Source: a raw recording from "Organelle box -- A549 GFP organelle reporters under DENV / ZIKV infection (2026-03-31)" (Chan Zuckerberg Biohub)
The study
Live A549 human lung adenocarcinoma cells, each well carrying one GFP-tagged organelle marker, are imaged in 3D every 6 h on a spinning-disk confocal: two uninfected wells, one Dengue and one Zika virus well. With this marker there are 17 uninfected, 9 Dengue and 9 Zika fields.

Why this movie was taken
It is one uninfected field (well A3), a baseline for the infected wells; it was not picked for any event. Left panel: GFP-EEA1, a marker for early endosomes, as a maximum projection that may not span the full cell depth, shown at gamma 0.7 with fixed contrast; the brightest parts can saturate. Right panel: label-free phase of the same field, one plane, reconstructed from brightfield. Scale 0.352 µm per pixel; no scale bar or clock is visible in the frames shown. Only 4 frames, at 0, 6, 12 and 18 h after the first; cells can move, divide or detach unseen between them. There is no correction for bleaching, drift or focus. Fields of one well may overlap and are not independent replicates.

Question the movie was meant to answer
In uninfected cells, what do the EEA1 signal and the cells' shape, number and position look like at each time point, and does anything change over 18 h?

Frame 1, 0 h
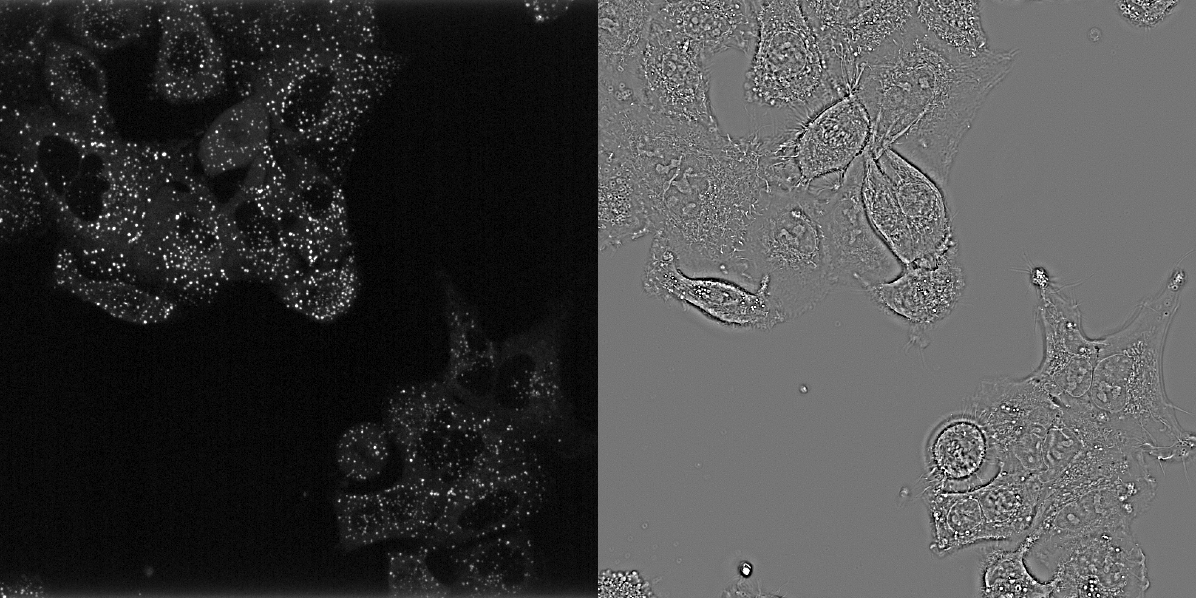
These A549 cells, an epithelial line from lung adenocarcinoma, are running the first sorting station of endocytosis. From other work, EEA1 cycles between the cytosol and early endosomes, where it binds active Rab5 and the lipid PI3P and tethers vesicles so they can fuse (PMC7194439). Cargo is then recycled or sent on toward lysosomes. Dengue and Zika viruses enter cells by endocytosis (PMC2592694, PMC7069030), so this uninfected field shows how the compartment looks, and how much it varies, without virus.

The cells form two islands, about 15 µm apart at their closest, and most are thin and well spread. Each holds many separate GFP-EEA1 puncta scattered through the cytoplasm, sparser over the dark nuclei, as expected for a dispersed early endosome population with no single dominant cluster. A faint haze between puncta fits the unbound cytosolic pool. Cells differ: the lower island's endosomes are generally dimmer, perhaps from lower tagged-protein levels, projected depth or uneven illumination. One compact cell in the upper island has a stronger haze and few bright puncta. Height may add to the haze, but an equally thick-edged neighbour has no more haze than flat cells, so less EEA1 on membranes or more tagged protein probably contributes. A round cell at the lower island's edge, about 18 µm across with fine fibres to the substrate, is probably in mitosis: its haze is nearly as strong at the centre as at the rim, with no nucleus-shaped gap, and phase shows no nuclear outline. Weak attachment can also round a cell, and the chromosomes are unlabelled.

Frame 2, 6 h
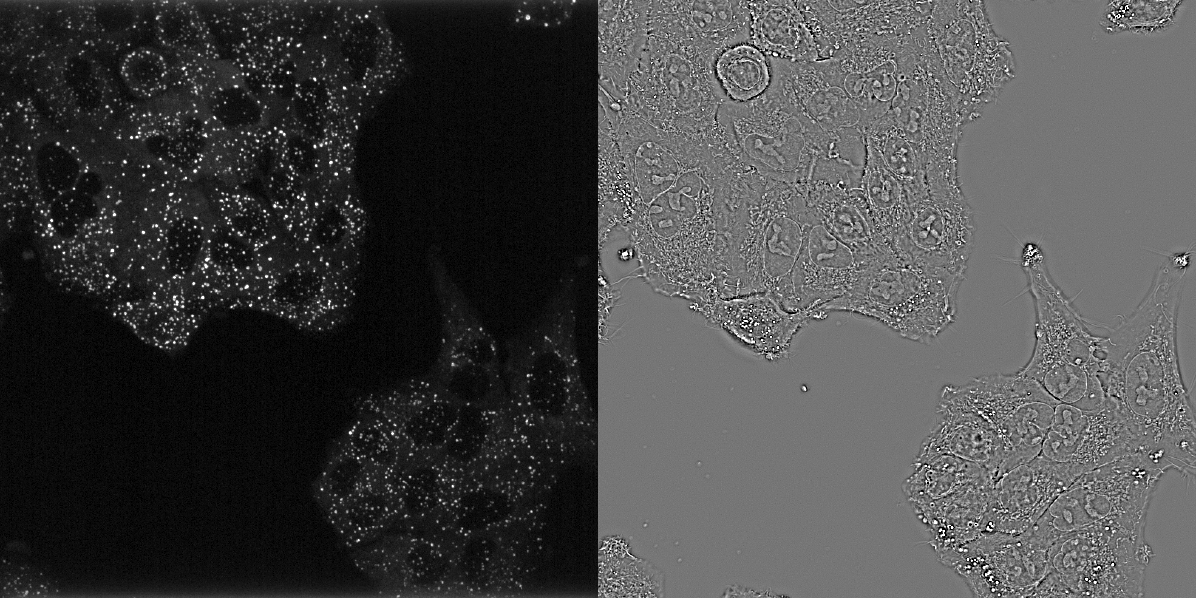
The upper island has closed into a more continuous epithelial sheet, and the lower island has closed its clefts too. Upper-island cells have spread over the bare wedges and pockets between them, and most of the thick phase edges are gone, leaving broad, flat cells. This probably reflects actin-driven spreading and new cell contacts, with some division. The two islands are also nearer, about 9 µm apart at their closest. Nucleoli are clearer, consistent with flattening, though a different focal plane could contribute.

The early endosomes stay separate and dispersed through this reshaping, with the lower island still dimmer. The hazy compact cell has gone, but flat cells near its place show patches of equally strong haze with few puncta, so height alone does not explain that state; its identity cannot be followed across 6 h.

The round cell at the lower island's edge has been replaced by flat cells. Four interphase nuclei now lie where there had been that cell and two nuclei, so it probably divided and its daughters respread, though no division was caught and a neighbour could have moved in. One upper-island cell is now round, but it differs from the earlier one: EEA1 puncta ring a dark, nucleus-shaped centre and phase shows an outline around it. Its nuclear envelope therefore seems intact, which fits early prophase, a daughter not yet respread, or an interphase cell losing adhesion, more than metaphase.

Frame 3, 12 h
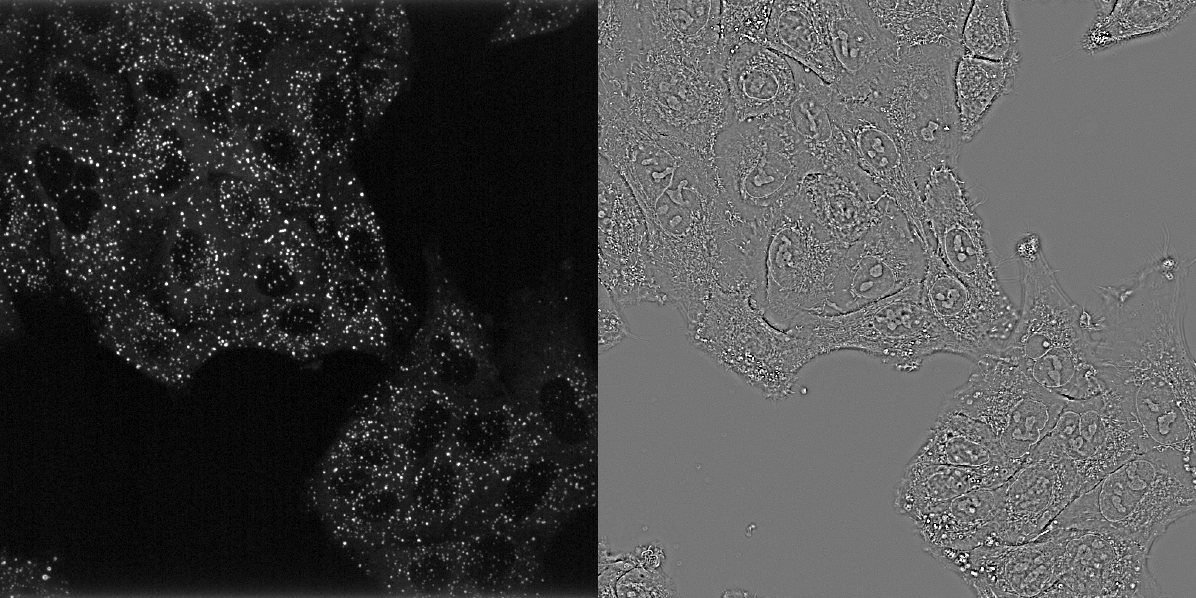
The two islands have met. Cells at the upper island's lower corner have moved into the gap and now appear to touch the tapered cell of the lower island. The approach is mutual: the upper corner has advanced roughly 20 µm, while the tapered cell's body has broadened toward it and its nucleus has moved about 8 µm the same way, although its long tip has hardly moved. Leading-edge protrusion with neighbours following is the likely mechanism, since epithelial sheets commonly advance into free space this way. One plane cannot show whether junctions have formed. In the lower island, the cell beside the tapered one now has a broad, thin lamella with few endosomes, consistent with its organelles staying nearer the nucleus.

Where the upper island's round cell stood there is now a small, partly spread cell with a single, sharply outlined nucleus inside a ring of cytoplasm. Respreading of the same cell is the simplest reading, since its nucleus already looked intact when it was round; a completed division is possible, but no pair of daughters stands out. Thick phase edges have returned between some upper-island cells, so the flattening at 6 h was not uniform or lasting.

EEA1 endosomes remain numerous, separate and dispersed as the cells move, and the lower island is still dimmer. Without infection, then, neighbours and cell shape change considerably without obvious clustering of this compartment.

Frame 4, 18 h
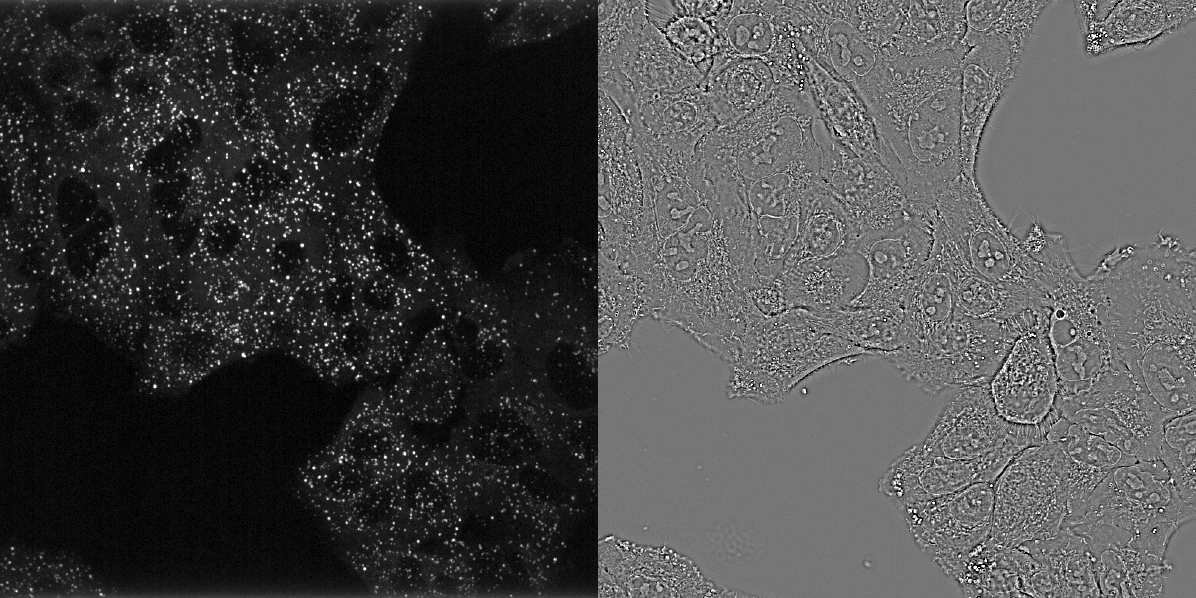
The two islands have consolidated their contact into a broad bridge of cells. Upper-island cells now fill the wedge beside the tapered cell, while the cell with the wide lamella has spread up to the tapered cell's other side, leaving only a shallow notch between them. The upper island's free border curves smoothly into the junction. Continued crawling and spreading probably drive this, with contractile tension along the border perhaps smoothing the curve, although actin is not labelled.

At the junction, one cell is compact and thick-edged, with fine spikes reaching its neighbours and GFP-poor gaps opened beside it. It is probably the spread cell that held this place 6 h earlier, now pulling in its margins and leaving retraction fibres. Its EEA1 puncta are scattered right across it, and neither phase nor the GFP haze shows a clear nucleus, which favours early mitotic rounding. Its height could hide a nucleus, and interphase cells that lose adhesion also round and leave such fibres (PMC10165398), so crowding or weak adhesion remain possible. Another compact cell and a narrow, spindle-shaped one lie within the upper island, so shape still varies as the sheet fills in.

Early endosomes remain numerous, discrete and dispersed, and the original lower-island region is still dimmer despite the merger. Over 18 h, these uninfected cells change shape and neighbours substantially without sustained EEA1 clustering; the 6 h gaps leave endosome traffic and divisions unresolved.

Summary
EEA1 joins early endosomes by binding Rab5 and PI3P and helps them fuse before cargo is recycled or sent toward lysosomes. In these uninfected A549 cells, that compartment stayed as many separate, dispersed puncta while the epithelium reorganised around it. At 0 h two islands lay about 15 µm apart, several cells were tall or compact, and a round cell at the lower island's edge, without a visible nucleus, was probably in mitosis. By 6 h both islands had closed internal gaps and flattened; that round cell's place held one more nucleus than expected without division, and a different round cell, with an apparently intact nucleus, had appeared in the upper island. By 12 h that cell had probably respread and the islands had met. By 18 h they shared a broad bridge, where one cell had become compact with probable retraction fibres. Protrusion, spreading and probably division closed the gaps. Endosomes remained dispersed through these changes, and the lower-island region stayed dimmer, so brightness varied more between regions than endosome arrangement did.

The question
Partly answered. All four frames show numerous discrete EEA1 puncta in the cytoplasm, sparser over nuclei (where the projection adds puncta above or below), without sustained clustering. Detected puncta rise from about 49 to 57 per 1000 µm² of cell area while their typical brightness hardly changes, so no bleaching loss is evident; part of the rise may be focus or flattening. Three other uninfected fields also keep dispersed puncta of similar apparent size. Shape and position clearly change: cells cover about half the field at 0 h and about 70% at 18 h, gaps close by 6 h, the islands touch at 12 h and merge broadly by 18 h, while individual cells round, flatten or become compact. Total cell number is not settled: one division is likely between 0 and 6 h, but cells may enter from outside and no division was captured. True endosome size is near the resolution limit. One field cannot define the uninfected range.

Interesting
1. A large upper-island cell seems to keep two closely apposed nuclei, seen as a joined EEA1-free area at all four times. From 6 h phase shows an outline between them, with the same nucleoli recognisable throughout. It is probably binucleate, after failed cytokinesis or fusion, although a deeply lobed nucleus is possible. Fairly sure that the arrangement persists; less sure of its cause. A DNA and membrane stain with frequent imaging would test it.

2. The dimmer lower-island signal persists after the islands meet: mean GFP per cell area there is about 45% below the upper island at 0 h and 35% at 18 h, although puncta density is similar at 18 h. Inherited differences in tagged EEA1 level could explain this, but clonality is a guess. Another field of the same well shows a similar drop in the same part of the image, so uneven illumination could contribute, although other fields show little or none. Moderately sure of the difference, not of its cause. Test with illumination correction, total-EEA1 immunostaining and lineage tracking.

3. Beside its nucleus, the tapered cell of the lower island carries a smooth, round body about 8–9 µm across with one dense spot, clear from 6 h onward and free of EEA1 signal inside. It may be a large vacuole past the early-endosome stage, or a small extra nucleus. Sure that it persists; low confidence in its identity. A DNA stain with a late-endosome or lysosome marker would separate these.

